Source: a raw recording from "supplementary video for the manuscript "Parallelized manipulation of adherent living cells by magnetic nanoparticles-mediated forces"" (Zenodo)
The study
The authors let cells take up magnetic nanoparticles by endocytosis (rhodamine-labelled, poly(acrylic acid)-coated maghemite, 8 nm cores, 2 mM for 18-24 h), plate them on a PDMS-coated array of 100 µm permalloy (nickel-iron) pillars, and film them while external magnets magnetise the pillars. The stated gradients are 1,000-10,000 T/m within tens of µm of two opposite pillar edges.

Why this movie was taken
It is one of the authors' selected example fields, from a set covering several cell types; a second cortical neuron movie covers later times (23-56 h). There is no nanoparticle-free control movie. Here, primary mouse embryonic (E15-16) cortical neurons are on a poly-D-lysine/laminin-coated array at 37 °C, 5% CO2. Grey is transmitted light; red is nanoparticle rhodamine, uncalibrated. The black block at the top is the lower part of one pillar, 100 µm wide; its bottom edge is a magnetic pole. The 100 mT field runs along the image's vertical axis and is on throughout. 80 frames, 5 min apart, 0 h to 6 h 35 min of a 24 h experiment; about 0.53 µm per pixel. The eighth frame (35 min) has a contrast glitch. This is a compressed overlay with labels cropped or covered; bleaching correction is unknown, and cells behind the opaque pillar cannot be seen.

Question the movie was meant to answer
With the field on, do the cells and the red signal change position or shape relative to the pillar, and if so, which ones, when and in what direction?

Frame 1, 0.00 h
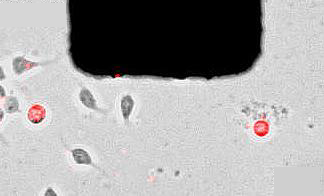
These are freshly plated embryonic cortical neurons, newly postmitotic cells that attach to laminin through integrins, probe with actin-driven growth cones and extend microtubule-filled neurites, one of which normally becomes the axon. They took up the nanoparticles by endocytosis, so the particles should sit in endosomes and lysosomes that motors carry along microtubules. The magnetised pillar edge adds an outside pull on those vesicles. The test is whether it can drag them through the cytoplasm, or move a whole cell, against motors, cytoskeleton and adhesion. The force should rise with particle load and fall steeply with distance.

At the start, most neurons are spindle- or teardrop-shaped, with somata about 10 µm long and one or two short processes, so they are attached and just beginning to polarise. Load is very uneven. The neuron beside the pillar's flank holds a rhodamine cluster at the base of its process, as expected for endosomes, while the two nearest the pole show little or none. The brightest signal fills two rounded, neurite-free cells, probably poorly attached or dying; the one among debris suggests death. Rhodamine already at the pole edge may be captured particles or a fragment. With no earlier frame, none of these positions can yet be credited to the magnet.

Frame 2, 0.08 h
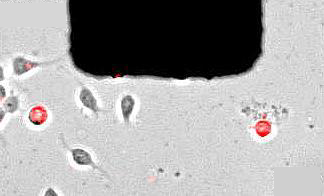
The neurons hold their positions in these first five minutes, so any magnetic pull on their vesicles is not yet enough to shift an attached cell. The flank neuron keeps its rhodamine cluster at the base of its process, where endosomes would normally be held by motors, microtubules and crowded cytoplasm. The two neurons nearest the pole also stay put, as expected given how little label they carry.

The lower neuron now shows a longer process on its upper side. Growth cones can advance several micrometres in this time, but halos sharpened around every cell, so better focus may simply have revealed an existing neurite.

The two heavily loaded round cells shift by only a micrometre or two, partly shared with nearby debris, and neither moves toward the pole. That fits weakly held cells jostling, not magnetic capture. Rhodamine at the pole edge remains, with no visible new arrivals.

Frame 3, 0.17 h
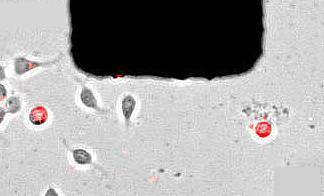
The neurons are still exploring, reshaping their processes while their somata stay anchored. The neuron beside the pole's corner shows a thicker process toward the pillar and a simpler opposite end, as expected of growth cones that extend, probe and withdraw within minutes. It carries little visible label, so this reach toward the pole is not evidence of pulling. The lower neuron keeps its upper process, though slightly shorter, while the opposite one fades, through thinning, withdrawal or a focus change.

In the flank neuron, the rhodamine cluster lies only about 1 µm further toward the tapering process base after allowing for the shift of the whole field, and the soma shares nearly half of that. The process already reaches to within a few micrometres of the pillar and ends in a broader, ragged patch, probably its growth cone. Motors carrying endosomes along microtubules could move the cluster this far, as could magnetic pull, since both point roughly toward the pillar here, but so small a step could also be chance.

The heavily loaded round cells still make no approach to the pole, and its rhodamine patch is essentially unchanged.

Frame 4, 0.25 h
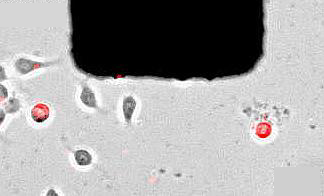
The flank neuron appears to be shifting its endosome cluster further into the process base. The rhodamine is more compact and about 1-2 µm nearer the pillar while the soma barely moves, so vesicles are moving inside an anchored cell. Two steps the same way hint at directed transport, but outward-moving motors and magnetic pull would both act in this direction. The distal process looks thinner, so extension is not carrying the cluster.

The heavily loaded round cell on this side takes its first step toward the pillar corner, roughly 1.5 µm beyond the small drift of the field. Its label-poor crescent faces away from the pillar, which could reflect vesicles gathered on the near side or simple rotation. A free cell should move far faster under even piconewtons, so it is probably still tethered or just jostling. The loaded cell among debris shows no comparable approach.

The lower neuron rounds slightly as its upper process fades, probably withdrawing. The little-labelled neurons nearest the pole hold firm.

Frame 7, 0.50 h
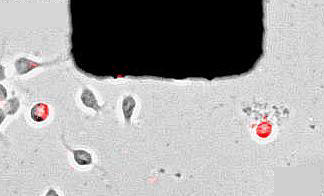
Inside the heavily loaded round cell nearer the corner neuron, the endosomes now lie asymmetrically. The label-poor zone has grown from a small crescent at the bottom to much of the side away from the pillar, leaving rhodamine on the pillar side. Magnetic pull could gather vesicles this way, but rotation of an already lopsided cell remains possible. Its centre has not advanced, so the earlier step toward the pillar was jostling.

The flank neuron keeps its process close to the pillar edge. Most of that process was already there at 0.17 h, so only its faint last few micrometres come and go, as a thin growth cone does when it probes or slips out of focus. No rhodamine travels with it: the cluster stays at the process base and slips about 1.5 µm back toward the soma, weakening the earlier hint of directed transport.

The lower neuron's long process reappears where a faint patch had persisted, so it probably never withdrew. The little-labelled corner neuron loses its pillar-side taper, develops an opposite process and shifts by only 1-2 µm away, consistent with its own motility.

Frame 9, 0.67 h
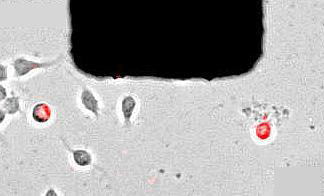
The flank neuron is probably consolidating the process it holds beside the pillar. The soma broadens into a cone that tapers smoothly into a thicker process base, as expected when microtubules and cytoplasm fill a young neurite. Its rhodamine stays at that base and none appears along the process, so neither motors nor magnetic pull has visibly carried endosomes outward. The cluster looks fainter, but so does the pole-edge patch, making a shared focus or brightness change likelier than vesicle loss.

The corner neuron again sends a thin taper toward the pillar, while its opposite process narrows. The earlier "loss" was therefore temporary, or the process was too thin to see. With little label, it is probably exploring by itself.

The nearer loaded round cell drifts about 1 µm toward the pillar side and keeps its lopsided rhodamine. The one among debris does not approach. So the persisting asymmetry could still reflect gathered endosomes or fixed structure, and capture remains unshown.

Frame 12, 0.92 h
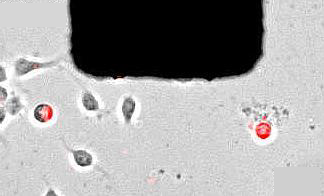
The flank neuron is consolidating its process, probably as microtubules and cytoplasm fill the shaft. The process thickens and is clearer toward the pillar, yet the rhodamine cluster stays at its base once the small shift shared with the soma is allowed for. Neurite growth thus continues without visible cargo being dragged outward.

The corner neuron first retracts its tail away from the pillar and rounds up, then a new small patch appears on that side, perhaps a growth cone. A faint thin neurite also seems to reach toward the pillar corner. With so little label, this looks like ordinary exploration.

In the nearer loaded round cell, the label-poor zone, first at the bottom, has moved round to the side, so the rhodamine half now points more sideways than toward the pole corner. That favours slow rolling of a lopsided cell over endosomes gathering in the magnetic pull. The cell advances only about 1 µm.

The loaded cell among debris gains a faint rhodamine patch beside it, perhaps a bleb or shed fragment, not directed at the pole.

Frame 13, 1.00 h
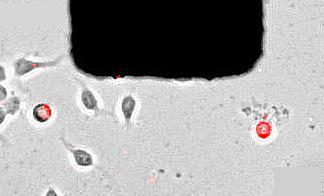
The neurons are remodelling their processes again, still with no sign that the magnet drives it. The corner neuron lengthens and sends a thicker taper toward the pillar while a short process connects its opposite end to the patch seen before. That patch was therefore probably the end of a thin process, and the cell is bipolar. Its soma advances only about 1 µm beyond the field drift. The lower neuron's upper process also thickens, as expected when microtubules and cytoplasm fill a neurite.

The flank neuron keeps its process at the pillar, but its endosome cluster stays at the base and looks more compact, so neither motors nor magnetic pull visibly carries it outward.

The nearer loaded round cell slips back by less than 1 µm, while its rhodamine side turns partly back toward the pole corner. This fits a loosely tethered, lopsided cell rocking, not steady capture. The faint patch beside the cell among debris has vanished, so my suggestion of a bleb or fragment there is unsupported.

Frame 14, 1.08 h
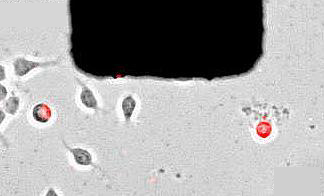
The flank neuron's endosome cluster fades almost completely, leaving only a faint trace at the process base, with no rhodamine further along toward the pillar. The drop comes within five minutes while the pole-edge patch stays bright, so bleaching alone does not explain it; focus, scattering of the endosomes or lost overlay signal could. Weak labels elsewhere, in the neighbouring cell clump and a free patch, have also dwindled over the first hour, so gradual bleaching or a display threshold probably contributes, and a missing signal is poor evidence that endosomes have gone. Nothing shows delivery to the pole. The process is also thinner and visibly shorter at its pillar end, which suggests partial retraction or a flattened tip too faint to see, so its consolidation is not yet secure.

The corner neuron extends its thin leading process to near the pillar corner, while its soma follows by less than 1 µm. The lower neuron's soma shifts similarly, and a process becomes clear on the side facing away from the pillar, making it bipolar. Such shifts fit ordinary neuronal exploration, since both cells carry little label.

The loaded round cells neither approach the pole nor clearly reorganise their rhodamine, so magnetic capture remains unshown.

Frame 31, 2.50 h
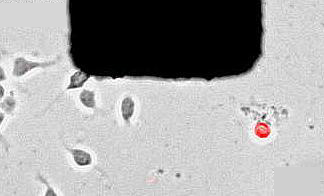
The magnet now very probably captures the nearer loaded round cell, the first event here that fits magnetic pull better than ordinary motility. Its rhodamine narrows from about 60% of the cell's outline to about 30%, less than simple turning of a once all-covering cap would leave, so endosomes probably packed together, though fading of weak label could exaggerate this. The cap faces the pillar's side of the cell but points some 30-60° off the nearest pole corner, beside a small dark body, perhaps a bleb or debris. At 2.33 h the cell is angular and has shifted about 2.5 µm toward its capped side. By 2.42 h it has left its site, and a spindle-shaped cell lies about 19 µm away at the corner, trailing a thread back along that path, probably a stretched tether. It then shortens against the pillar. Such a jump, over 200 µm/h, far exceeds the mean of about 53 µm/h for migrating E15 cortical neurons on fibres (PMC2440755), so a weakening anchor probably gave way. The arriving cell shows no rhodamine; its loaded front may be hidden behind the pillar, so identity is inferred.

The loaded cell among debris, similarly distant, stays put, perhaps stuck. The little-labelled neurons hold position while remodelling neurites.

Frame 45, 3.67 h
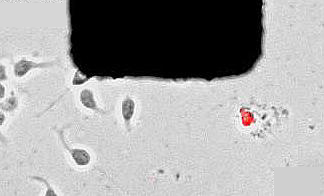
The heavily loaded cell among debris now moves too, so "perhaps stuck" described a delay rather than a permanent hold. It loses its smooth round outline, turns angular, then becomes lobed and shifts about 10 µm obliquely toward the pillar. More than half of that comes in the last 15 minutes, with all of its visible rhodamine moving along. Fragments appear behind it, probably torn off or uncovered. Magnetic pull on packed endosomes, overcoming a weakening anchor, fits the load and direction. However, it creeps rather than jumps and moves more sideways than straight to the nearest edge, so a crawling, debris-eating cell such as a microglia remains possible.

The presumed captured cell stays pressed against the corner, with less of it visible. A straight thread still runs back along its path, supporting a stretched tether, though its identity remains inferred.

The little-labelled lower neuron extends its upper process to roughly 15 µm, ending in a forked growth cone, while its soma stays anchored: ordinary neurite growth continues under the field.

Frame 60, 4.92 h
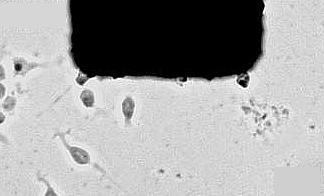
The second heavily loaded cell reaches the pillar in two stages. It first pushes a thin process, almost free of rhodamine, toward the pole: the tip advances about 10 µm from 3.67 to 4.08 h while the body moves only about 5 µm. The process touches the edge by 4.17 h, and the body with its rhodamine then follows about 13 µm in 15 minutes, reaching the pole near the corner at 4.33 h and staying. Migrating neurons also alternate leading-process extension with movement of the cell body (PMC7490296), and this pace, near 1 µm/min, matches migrating cortical neurons (PMC2440755). Active crawling therefore explains the journey about as well as magnetic pull on endosomes, which might be expected to draw the load out in front; the two may combine. The debris stays behind. Rhodamine halves by 3.92 h, well before contact, and is gone by 4.58 h although much of the cell stays exposed, so hiding behind the pillar is a weaker explanation than lost fluorescence or a missing overlay. A small dark body also collects along the pole edge from about 4.6 h, origin unknown.

The flank neuron appears to be dying: its soma condenses abruptly between 4.33 and 4.42 h, then rounds into a small dense body within pale, granular cytoplasm, suggesting nuclear condensation. That body lies away from the pillar, so it is not magnetically gathered endosomes, and the cause is unknown.

The corner neuron loses its tail and rounds up without being drawn in. The lower neuron thickens a process facing away from the pole, so neurite growth continues independently.

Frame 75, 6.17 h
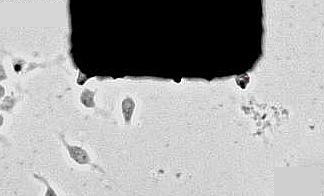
The second cell stays at the pole corner, and its load is visible again. Patchy rhodamine reappears inside it around 5.92 h, is clearest at 6.00-6.08 h and nearly gone again at 6.17 h, while the cell keeps its place and its old debris patch stays behind. This shows that the missing signal at 4.92 h was not lost particles, but it does not show whether magnetic pull or the cell's own adhesion holds it there. The signal's visibility is intermittent, so the flank neuron's earlier fading cluster says little about its endosomes.

The first corner cell shows no rhodamine even then, so its load is hidden or its identity is wrong. The straight thread behind it has vanished, perhaps a tether that broke or withdrew. The small dark body on the pole edge becomes compact and stays, still without rhodamine.

The flank neuron's death advances: its dense body darkens and separates from shrinking cytoplasmic remnants, without moving toward the pillar.

The two little-labelled neurons nearest the pole hold their ground, as expected when adhesion exceeds a weak pull. The lower neuron loses its forked growth cone, leaving a thin taper, probably ordinary retraction.

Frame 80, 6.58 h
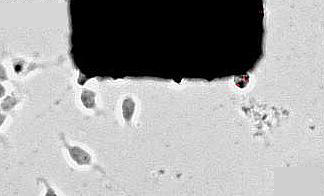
The second loaded cell stays at the pole corner, and its rhodamine returns as scattered patches, clearest at 6.50-6.58 h. The patches lie on both the pillar side and the outer side, so magnetic pull has not visibly packed all the endosomes against the pole. They are probably held by a crowded or collapsed cell interior, though the intermittent signal limits this reading. Rhodamine also flashes on the pillar's flank at 6.50 h and is almost gone by 6.58 h, too brief to count as an arrival.

The first corner cell stays put, still without rhodamine. The corner neuron shows a faint process facing away from the pole, so the tail I called lost has either regrown or was too thin to see. The lower neuron remains bipolar and anchored. The flank neuron's dense body is static, and pale remnants still reach toward the pillar.

Overall, two heavily loaded cells left their sites and cells came to rest at the two pole corners, while anchored, little-labelled neurons stayed. The first cell's jump fits magnetic capture best, though its identity at the pole is inferred; the second moved behind its own process and may have crawled. Without a particle-free control, the magnet's role remains an inference.

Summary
Attached neurons hold laminin through integrins, while any nanoparticles they took up lie in endosomes bound to motors and crowded cytoplasm. The magnetised pole pulls on those endosomes, so movement depends on load, distance and grip. From 0 to 1.08 h all somata stayed near their sites while neurites extended and withdrew. The first heavily loaded round cell then concentrated its rhodamine into a cap on its pillar-facing side, became angular, and disappeared between 2.33 and 2.42 h as a cell appeared about 19 µm away at the nearest corner.

The second loaded cell became lobed and moved obliquely about 10 µm by 3.67 h. It then extended a thin, almost rhodamine-free process that touched the pole by 4.17 h, and its loaded body followed about 13 µm in 15 minutes, arriving at 4.33 h. It can be followed in every frame, so its identity is secure. The cell stayed, but its rhodamine was invisible from 4.58 h until about 5.9 h. The little-labelled neurons remained anchored to 6.58 h, but the flank neuron condensed at about 4.4 h and had probably died.

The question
Partly answered. Two cells changed position toward the pole corners: the first between 2.33 and 2.42 h, the second from about 3.2 h to 4.33 h. The second visibly carried its rhodamine; the first cell's arrival is inferred. Both changed shape before arriving. The two neurons nearest the pole stayed within a few micrometres, with neurites pointing both ways.

Inside neurons, no sustained rhodamine movement toward the pillar was shown; the flank cluster's early steps of 1-2 µm partly reversed, then its signal faded. Weak rhodamine faded in several places over the first two hours, so its absence does not show that endosomes left. The first cell exceeded 200 µm/h, well above the mean of about 53 µm/h for E15 cortical neurons migrating on fibres (PMC2440755), and magnetic capture is its likeliest cause. The second cell's pace, near 1 µm/min, also permits crawling. No particle-free or field-off control separates these.

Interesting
First, the two round cells hold far more rhodamine than the neurons. They may be phagocytes such as microglia, which take up most magnetic nanoparticles in mixed primary neural cultures (PMC3326704), or dying cells that bind particles; the second cell's process argues against its being dead. The unequal signal is clear; the identity is a guess. Staining for Iba1, neuronal tubulin and a death marker would test it.

Second, both cells left hours after the field came on, and the second led with a process nearly free of rhodamine, with its load in the body behind. Neurons migrate by a similar two-step sequence (PMC7490296). In the later cortical neuron movie, by contrast, a rhodamine spot appears at the pole and is then seen joined to its cell by a process, closer to what pulled endosomes should do. Adhesion loss may set the timing, and active crawling may contribute. I am confident of the delay and the order, less so of the cause. Imaging adhesions and actin with the field on, off or rotated would separate these.

Third, the flank neuron's soma collapsed into a dense body while nearby neurons survived. This suggests death, fairly confidently, but not its cause; particle toxicity, local stress or ordinary culture loss are possible. Caspase and membrane-integrity dyes across particle doses, with and without field, would test this.

